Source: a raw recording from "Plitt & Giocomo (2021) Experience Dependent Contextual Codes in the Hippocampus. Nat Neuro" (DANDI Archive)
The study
Head-fixed mice run along virtual-reality tracks whose appearance is blended between two extremes (morph 0 and 1) while hippocampal CA1 is imaged through an implanted cannula. Groups differ in which blends they saw in training; the study asks how prior experience shapes CA1 representation of position and context.

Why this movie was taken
One of many sessions collected to relate CA1 activity to position and track appearance; the excerpt was not chosen for its content. Awake male mouse F2 (CaMKII-cre), frequent morph group (all blends equally often). Two-photon imaging of GCaMP6f (AAV1-CAG-FLEX) in excitatory neurons of the pyramidal layer; brighter when calcium rises. Left: fluorescence. Right: same field, rise above each pixel's clip median divided by local noise; fine speckle is noise. 140 frames, 44.95 s, about 0.32 s apart (5 raw frames averaged, smoothed over neighbouring frames, 2x2 binned, rigidly aligned; bleaching uncorrected). Scale not recorded. Laps: 82 (morph 1) until 0.5 s; 83 (0.25) 2.8-13.8 s; 84 (1) 25.7-38.9 s; 85 (0.5) from 41.3 s. Reward 31.9 s (249 cm). Licking 9.3-9.6 and 31.8-33.6 s. Running slowest at 18-20 s (4 cm/s), between laps. None of these is shown in the picture.

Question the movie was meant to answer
Which cells become active, when, and does this relate to position, track appearance, running or reward?

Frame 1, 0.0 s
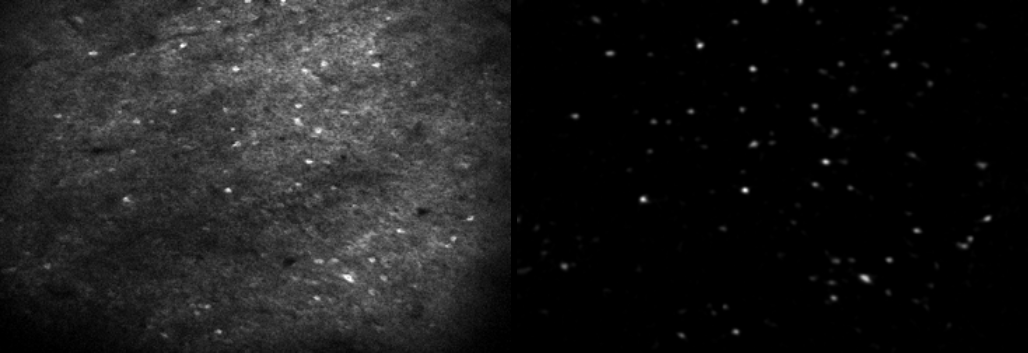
Pyramidal neurons of CA1 fill this field, packed into a thin layer and seen through their GCaMP6f: when a cell fires a burst of spikes, calcium enters through voltage-gated channels, binds the sensor and brightens the soma for a second or so, outlasting the spikes. The diffuse glow between somata probably comes from resting indicator in quiet cells and from their processes; the small dark gaps are probably vessels. In other CA1 recordings, many of these neurons are place cells, driven by CA3 and entorhinal input and held sparse by inhibitory interneurons, which are not labelled here. Each fires in a limited stretch of track, and a changed context can silence, shift or recruit it (remapping). Laps at morph 1, 0.25, 1 and 0.5 will probe whether the active set follows position, appearance, running or reward.

The mouse is finishing lap 82, at morph 1. A few dozen somata stand above their own clip median, a few strongly, while most of the layer stays quiet. The active cells are scattered, with inactive tissue between them, as expected if neighbouring CA1 cells need not share place fields. Some may code the track's end, but one frame cannot separate that from running or chance firing, and some glow may be calcium decaying from earlier spikes.

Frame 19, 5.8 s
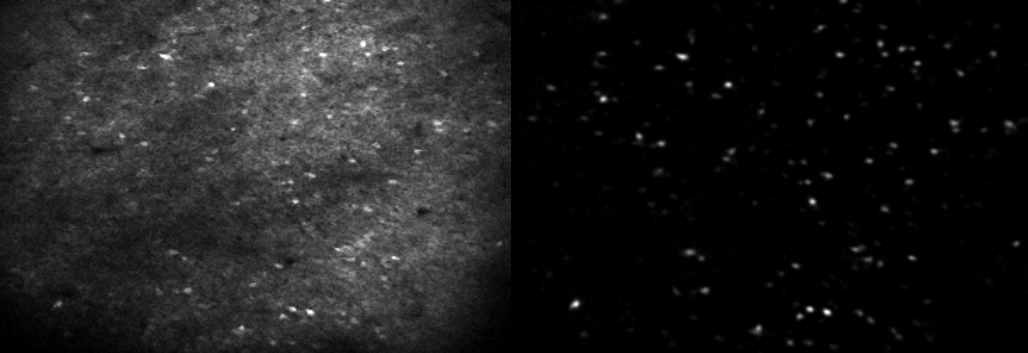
CA1 hands activity from one sparse set of pyramidal cells to another as the mouse leaves lap 82, crosses the inter-lap gap and starts lap 83 (morph 0.25). Most cells prominent at the end of lap 82 have faded; one elongated soma stays bright to 1.0 s, then is lost by 2.9 s. A different group lights up in the gap by 1.9 s. One of its cells, beside a small dark vessel, stays strong until 3.9 s, past the lap start, then dims: probably repeated bursts, since a single burst should decay sooner. Two close neighbours then come on in turn, by 3.9 and 4.9 s, and are still bright now.

This staggered relay fits place cells firing as the mouse passes through successive fields, with inhibition probably keeping each set small. Activity in the gap means not every cell here is signalling track position. The appearance changed along with position, so remapping cannot yet be separated from movement along the track.

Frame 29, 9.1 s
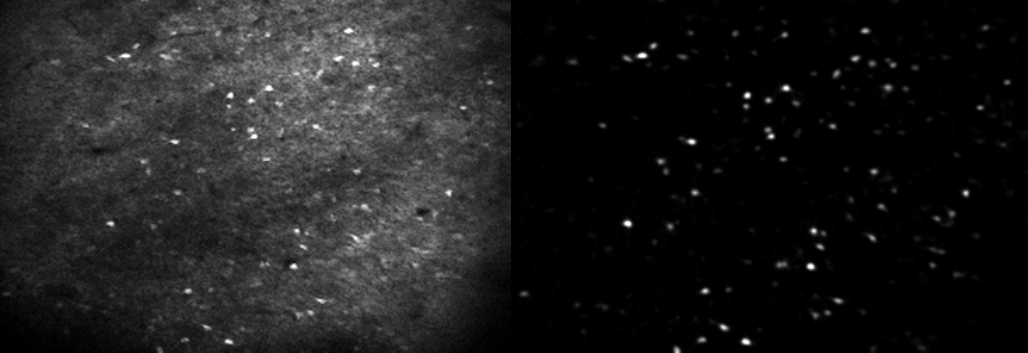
CA1 keeps handing activity on as the mouse runs through the middle of lap 83 by time, with context held at morph 0.25. Of the two neighbours bright at 5.8 s, the later recruit dims slowly and is still visible past 8 s, whereas the other is lost by about 7.1 s, so their activity ends independently. A large elongated soma, barely rising at 5.8 s, is near its peak by 6.5 s, holds to about 7.8 s and dims by 9.1 s: fast calcium entry during a burst, probably further spikes, then slow clearance and sensor unbinding.

By 7.4 s several somata come on in one patch, with another beside a small vessel. Within the patch one cell soon fades, while in a touching pair the second, silent at 7.4 s, overtakes the first by 8.4-8.7 s, so even neighbours keep separate timing. Other cells join only at 9.1 s.

With appearance fixed and no reward or licking yet, this turnover needs no context change and fits successive place fields. Elapsed time or running could also contribute; only repetition on later laps can test position. The last recruits just precede licking, but temporal smoothing makes that order uncertain.

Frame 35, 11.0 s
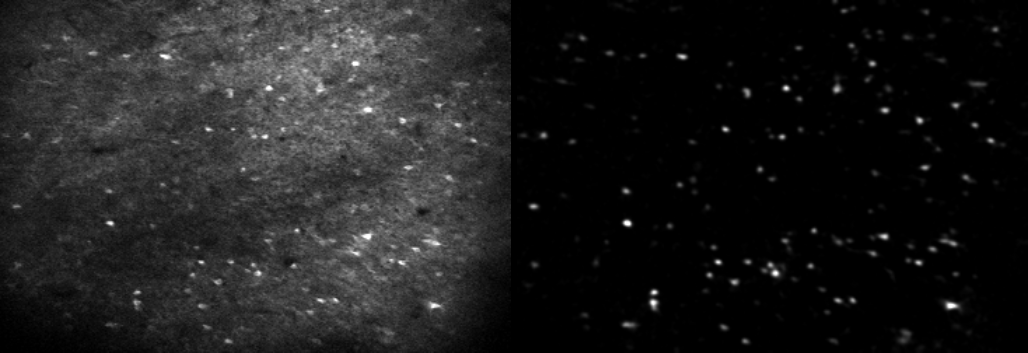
CA1 keeps replacing its active set through the later part of lap 83, still at morph 0.25, and the brief licking at 9.3-9.6 s brings no field-wide synchronous burst. The touching pair has dropped out, and the cell beside the small vessel wanes steadily to a faint remnant.

Recruitment is staggered instead. One soma brightens from 9.4 s, and its neighbour follows about a third of a second later, staying strong at 11.0 s as the first dims. Elsewhere a soma comes on by 9.7-10.0 s, and a cell close beside it becomes prominent only at 10.7-11.0 s. A small cluster near the vessel joins last. Each rise takes a few frames and the fall longer, as expected of bursts followed by calcium clearance.

Successive place fields fit this better than one shared lick signal, though single cells could still be lick-related. One soma stays bright throughout, so it probably keeps bursting, perhaps across a broader field.

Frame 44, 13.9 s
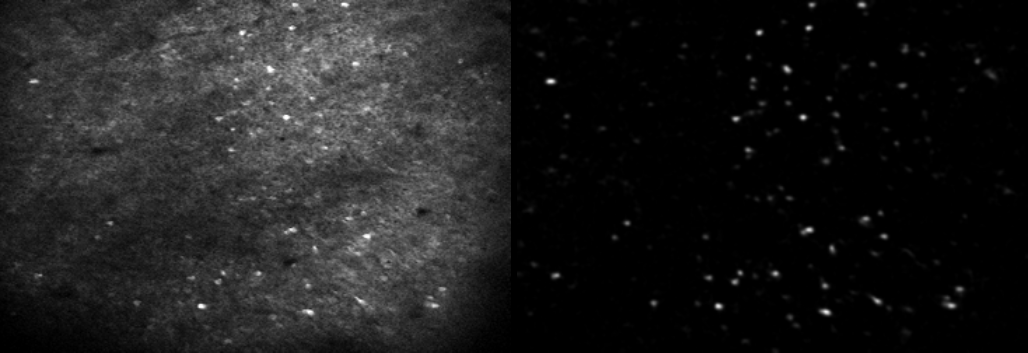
CA1 replaces most of its active set again as the mouse completes lap 83, still at morph 0.25, and ends the lap with a much smaller one. In the cluster near the vessel, the strongest soma peaks around 11.6-12.3 s and has waned by 13.6 s. A nearby cell brightens by 11.6 s and holds until about 12.9 s, while another, faint at 11.6 s, peaks around 12.3-12.9 s and is still bright at 13.9 s. Sustained signals like these probably need repeated bursts. In a close pair prominent at 11.0 s, one cell fades before the other, so neighbours again keep separate timing.

A later group, including a touching pair and an isolated soma far from it, appears by 12.9 s and strengthens by 13.6 s; others join only at 13.6-13.9 s. Much of this recruitment precedes the lap's end at 13.8 s, so leaving the track cannot have triggered it. Late-track place fields fit, though running or elapsed time could contribute.

The number of clearly active cells falls by about half between 11.0 and 13.9 s. The mouse speeds up over the same stretch, from about 28 to 45 cm/s, so each field is crossed faster and fewer calcium signals overlap; a sparser late-track code is an alternative.

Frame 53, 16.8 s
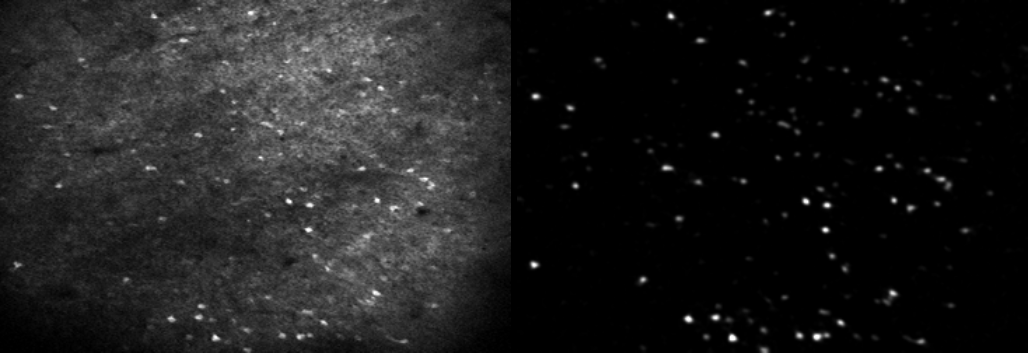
CA1 keeps recruiting new pyramidal cells after lap 83 ends, so its staggered activity does not need the track itself. Most late-lap cells dim by 14.9 s. A row of neighbouring somata lights up within about a second, but not at once: the cell at one end peaks at 14.2 s and is fading as the next members peak at 14.6-14.9 s, and those toward the other end follow at about 15.2 s. The row is dimming by 15.5 s. Closely timed firing may reflect shared input, though neighbours with successive firing would look similar. An elongated soma beside the row also peaks around 15.2-15.5 s, then declines.

In a nearby group, two cells lead at 14.9 s; one then wanes while the other stays bright to 16.2 s, probably through repeated bursts. A third is strong by 15.5 s, and a fourth, faint at 16.2 s, becomes bright at 16.8 s. More cells join near the vessel and along one edge of the field.

The sparser set at 13.9 s therefore did not persist into the gap. Elapsed time, distance run or changing speed could drive these cells; the slowest running is still ahead, so it cannot have triggered them.

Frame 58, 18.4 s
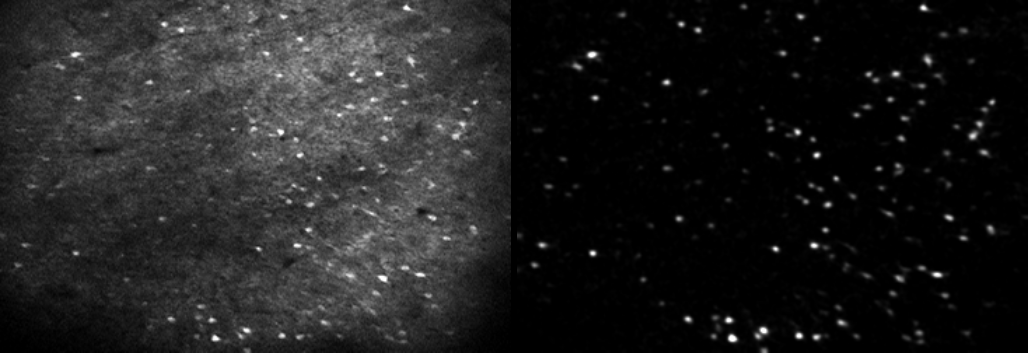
CA1 recruits a broad new set of pyramidal cells as the mouse enters its slowest running of the clip, still between laps. Until 17.5 s the usual relay continues: several strong cells wane while others rise singly, and in one close pair the first leads at 17.5 s before the second overtakes it by 17.8 s. Between 17.8 and 18.4 s the number of clearly active cells rises by about half, almost entirely in one half of the field, where it nearly doubles; the recruits include a cell beside the dark vessel and a cluster farther off. A group along one edge stays bright throughout, probably through repeated bursts.

This closer timing suggests shared input, perhaps tied to running state. The mouse had already slowed from about 41 cm/s (14-16 s) to 12 cm/s (16-18 s) before most recruits came on, and it then averages 4 cm/s. Near-stopping therefore fits at least as well as deceleration. Elsewhere, low speed favours sharp-wave ripples, which co-activate CA1 cells, but this sensor cannot resolve them, and many rises build over several frames. Because the change is regional and thin processes also appear, a slight focal shift could contribute.

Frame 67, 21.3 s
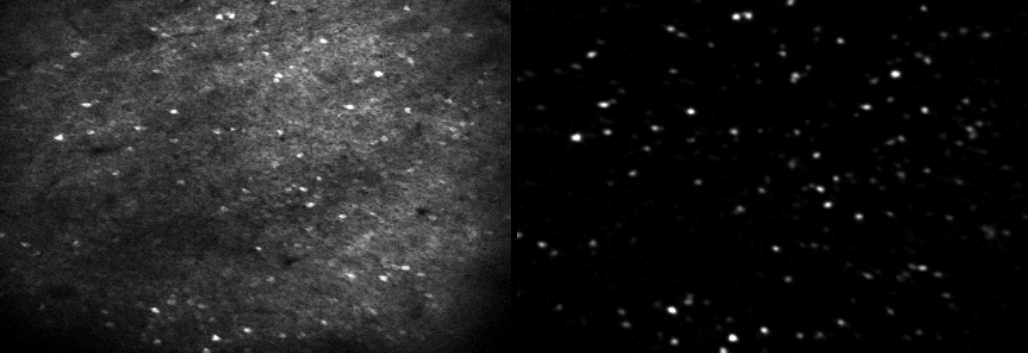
CA1 turns over more slowly while the mouse runs slowest, then brings in a new set as that slow period ends. Few new cells come on between 18.8 and 20.4 s, under three per third of a second against about seven during lap 83. Many cells of the broad recruitment dim between 18.8 and 20.0 s, but nearly half of those active at 18.4 s are still bright at 20.7 s. This outlasts a typical single GCaMP6f transient, so those cells probably keep firing. Some exchange continues: one soma peaks near 19.4-20.4 s, and another, absent at 19.4 s, peaks at 20.4-20.7 s.

From about 20.4-20.7 s, cells start to join in the half of the field that was quieter, and by 21.3 s several are bright, including a close pair, while much of the core wanes.

If cells follow distance run, slow running should prolong each one's activity, as seen here. Yet about two fifths of the set is lost by 20.0 s, while at 4 cm/s the mouse covers well under 10 cm, so distance alone does not fit either. A mix of distance and time, or firing tied to low speed, remains possible; in rats, treadmill-running cells can follow either time or distance (PMC10712950). The recruits also fade at separate times while neighbours persist, which weakens a focal shift as the whole explanation.

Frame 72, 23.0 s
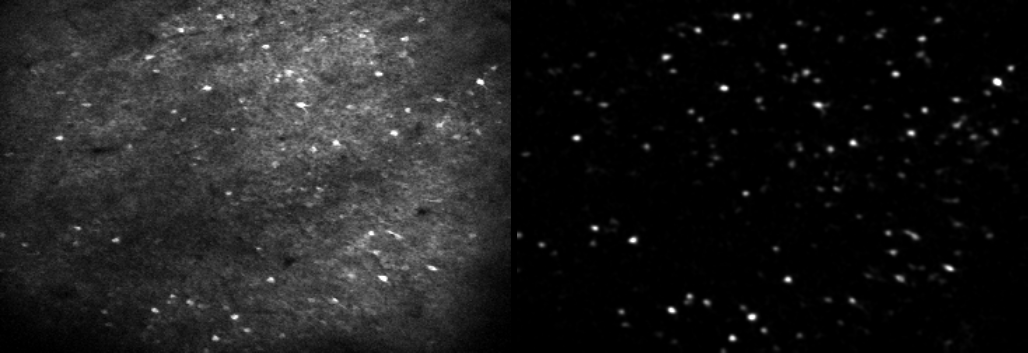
CA1 returns to a quicker, staggered relay between laps now that the slowest running has passed. New cells come on about three times as often as during the slowest seconds, at a rate similar to that in lap 83. In the close pair bright at 21.3 s, one cell drops out by about 22.0 s while its partner stays on, and several other recruits fade. One soma brightens by 21.7 s, holds to 22.3 s and is weaker by 23.0 s. Meanwhile another, distant from it, comes on at 22.0 s; a second group rises around 22.3 s and includes two cells still strong at 23.0 s, and one more brightens only at 22.6-23.0 s.

A few somata near one edge stay bright throughout, so they probably keep firing. Running has picked up only from about 4 to 14-15 cm/s, a third of its usual speed on the track. The quickening fits a dependence on movement, but recruitment this brisk at so slow a pace is more than distance alone would predict, so elapsed time may also drive the sequence. Lap 84 has not begun, so its appearance cannot be the trigger.

A thin curved structure brightens from 21.7-22.0 s and persists, probably a dendrite carrying calcium, although a small focal shift could also reveal it.

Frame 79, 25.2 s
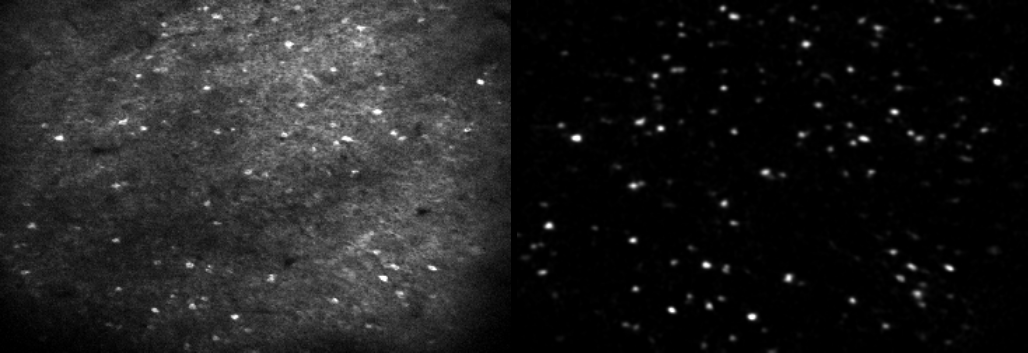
CA1 replaces much of its active set just before lap 84, with some cells sustaining their activity while others turn over. In a close pair of somata, the first is already strong at 23.0 s; the second rises from 23.6 s and dominates by 24.6 s, again showing separate timing in neighbours. In the half of the field that had been quieter, two cells peak around 24.6 s and are weaker by 25.2 s. Another becomes strong by 24.6 s and stays on, while several more, including a soma with a small companion, build steadily to 25.2 s.

Among these recruits, one older cell strengthens, one slowly fades and one holds before dimming slightly, so a focal shift is an unlikely sole cause. The thin curved process has largely faded by 24.6 s, consistent with a passing calcium rise.

Recruitment starts more than a second before the lap, so track entry cannot have triggered it. The mouse is also speeding up, from a mean of 15 cm/s over 22-24 s to 29 cm/s over 24-26 s. Increasing speed, elapsed time, distance run or anticipation of the lap could all contribute.

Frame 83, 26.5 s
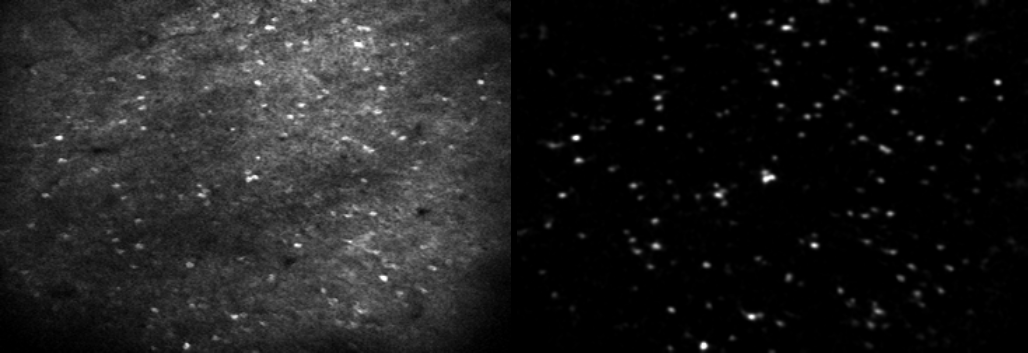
CA1 passes into lap 84 (morph 1, from 25.7 s) by continuing its staggered exchange, without a synchronous burst at track entry. One soma is already bright at 25.2 s; the soma touching it, barely visible then, rises from 25.5 s and dominates by 26.2 s as the first wanes. Two close neighbours elsewhere brighten together from 25.5 s, peak around 25.9-26.2 s and are dimming by 26.5 s, perhaps through shared input. These rises start around or just before track entry, too close to separate after temporal smoothing.

Later recruits are better candidates for start-of-track place fields: a soma beside a fading older cell builds from 25.9 s to 26.5 s, and two others emerge at 25.9-26.2 s. Many cells active in the gap dim gradually across the lap boundary, but one distant soma stays bright, probably through repeated bursts.

Appearance and position changed together here, so this turnover alone cannot show remapping.

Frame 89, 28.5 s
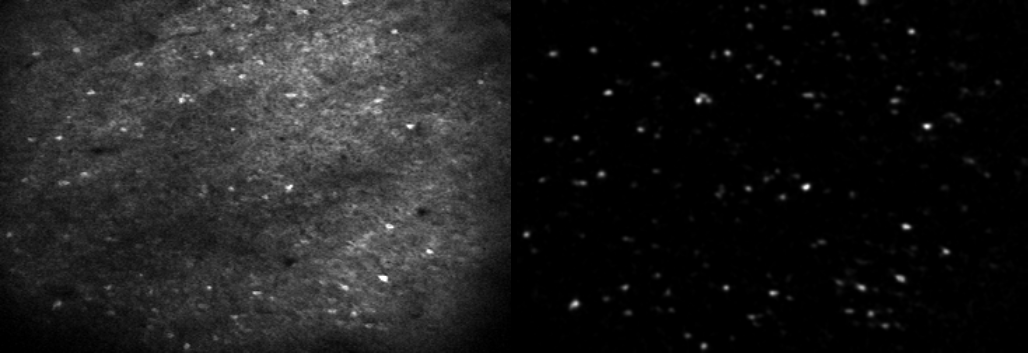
CA1 clears most of its lap-start set and brings in a smaller new one as the mouse runs the early part of lap 84, with appearance now held at morph 1. The touching somata prominent at 26.5 s decline over about a second and are faint by 27.8 s; a second tight cluster holds to 26.8 s before following. Their gradual, unequal fading fits calcium clearance after bursting stops in each cell.

Recruitment is staggered. One soma, barely visible at 26.5 s, is strong by 27.5 s and still bright at 28.5 s, probably through repeated bursts. Two close neighbours emerge around 27.5 s, one dominates by 28.1 s, and a third joins at 28.5 s. A cell beside a small dark vessel rises from 27.8 s, and others only at 28.1-28.5 s.

Successive early-track place fields fit, without needing another context change. Fewer somata are bright now, perhaps because gap-related firing has ended; running speed could contribute.

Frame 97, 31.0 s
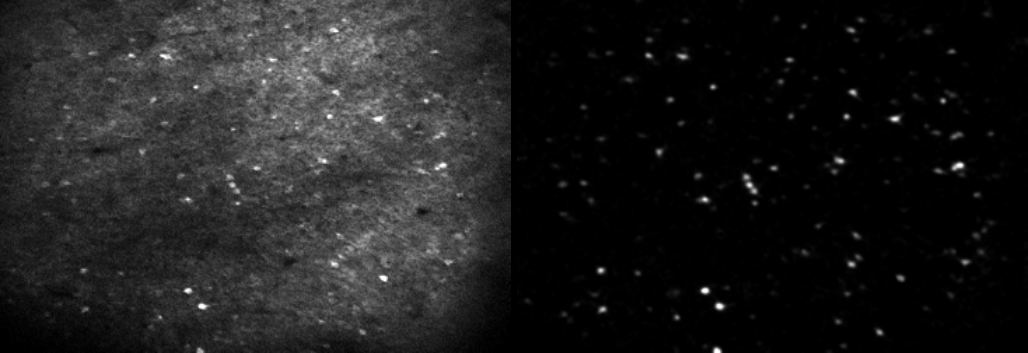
CA1 hands activity to a new set of pyramidal cells as the mouse runs toward the reward in lap 84, still at morph 1. Three somata prominent at 28.5 s weaken by 29.4 s and are lost or faint by 30.1 s. A distant cell brightens in between, peaks around 29.4 s and is gone by 30.7 s, while a small pair rises and wanes around 30.1 s.

Stronger recruits then build. A touching pair emerges at 29.8 s and keeps strengthening to 30.7-31.0 s; two other close neighbours are bright from 30.1 s. In a short row of somata, one leads at 30.1 s and the others join by 30.7-31.0 s as it loses its dominance. An elongated soma, barely present at 30.1 s, is strong by 30.7 s.

Much of this precedes licking (31.8 s) and reward (31.9 s) by a second or more, so neither triggered it. Place fields approaching the reward site fit, as could anticipation or changing speed.

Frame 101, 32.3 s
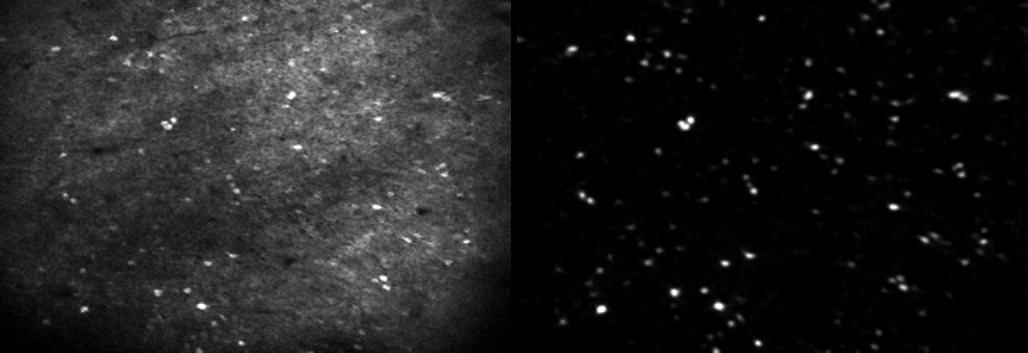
CA1 enlarges its active set as licking (31.8 s) and reward (31.9 s) arrive, but the increase is already under way. The number of clearly active cells grows by about two thirds between 31.0 and 32.0 s, then levels off. In a tight cluster of three somata, one first appears at 31.4 s; its two neighbours appear at 31.7 s and all three are strong by 32.0-32.3 s. An elongated soma and a distant cell with a thin process also start by 31.4 s, so reward cannot have triggered these early rises. The mouse had slowed on approach, averaging 15 cm/s over 30-32 s, so arrival at the site, anticipation or slowing could each recruit them.

Two other somata, faint at 31.7 s, and one near the dark vessel strengthen to 32.3 s. They are better candidates for a reward or lick response, though smoothing blurs their onset and place fields at this site fit equally well. Meanwhile the touching pair wanes, and in the short row the lead passes to an end cell before all dim.

The increase remains a scattered minority of the layer rather than a layer-wide burst. In related mouse work, some CA1 cells fire at fixed positions relative to reward (PMC12229899).

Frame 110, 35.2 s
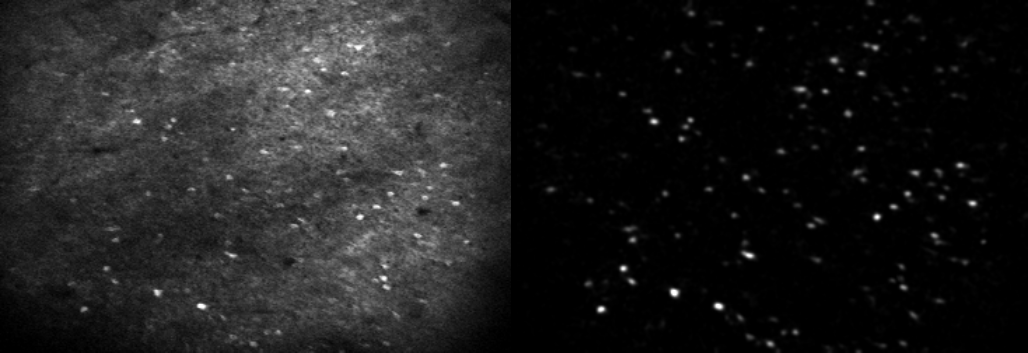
CA1 holds part of its active set through reward and licking, then returns to a quicker exchange once licking ends (33.6 s). In the tight cluster of three somata, one fades by about 33.3-33.6 s; the other two stay strong to 34.3 s and are faint by 35.2 s. Repeated bursts followed by calcium clearance probably explain this: the recorded track position advances only about 6 cm between 32 and 34 s, so the mouse lingers where these cells are active.

One soma, barely visible at 32.3 s, is bright from 33.0 to 34.3 s and then wanes. Its rise after reward makes it a candidate reward or lick cell, but a single event cannot exclude a place field. Another soma rises only at 33.6 s and peaks near 34.3 s, so ongoing licking cannot sustain it. A third dims around 33.0-33.6 s and brightens again by 34.3 s, showing renewed firing.

Several of these held cells weaken together from 34.6 s as the mouse runs on, averaging 40 cm/s over 34-36 s, and new ones strengthen by 35.2 s, consistent with leaving fields at the reward site for fields beyond it.

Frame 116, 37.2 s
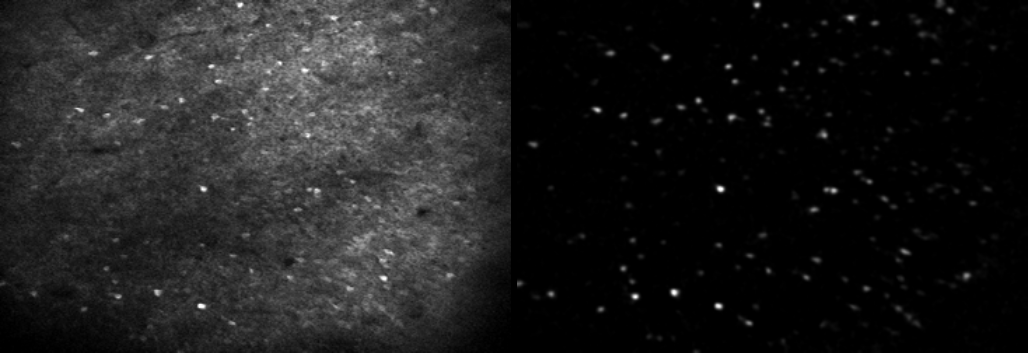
CA1 keeps handing activity on after the reward site, with licking over and appearance still at morph 1, so the exchange needs neither ongoing licking nor a context change. A strong soma at 35.2 s holds to 35.6 s and is nearly lost by 36.5 s, and an elongated one fades more gradually. In another spot, a soma emerges at 35.9 s, peaks at 36.2 s and wanes by 36.9 s. A touching pair recruits its members in turn: the first is clear by 36.5 s and its companion by 36.9 s. Two other neighbours also alternate, one peaking near 35.9 s and the second, faint at 36.2 s, strong from 36.5 s.

Two distant somata stay bright throughout, probably through repeated bursts. More recruits appear at 36.5-37.2 s, largely in a part of the layer that was quieter, as many cells on the other side dim. Their staggered onsets favour successive late-track place fields over one shared trigger, though running or elapsed time could contribute.

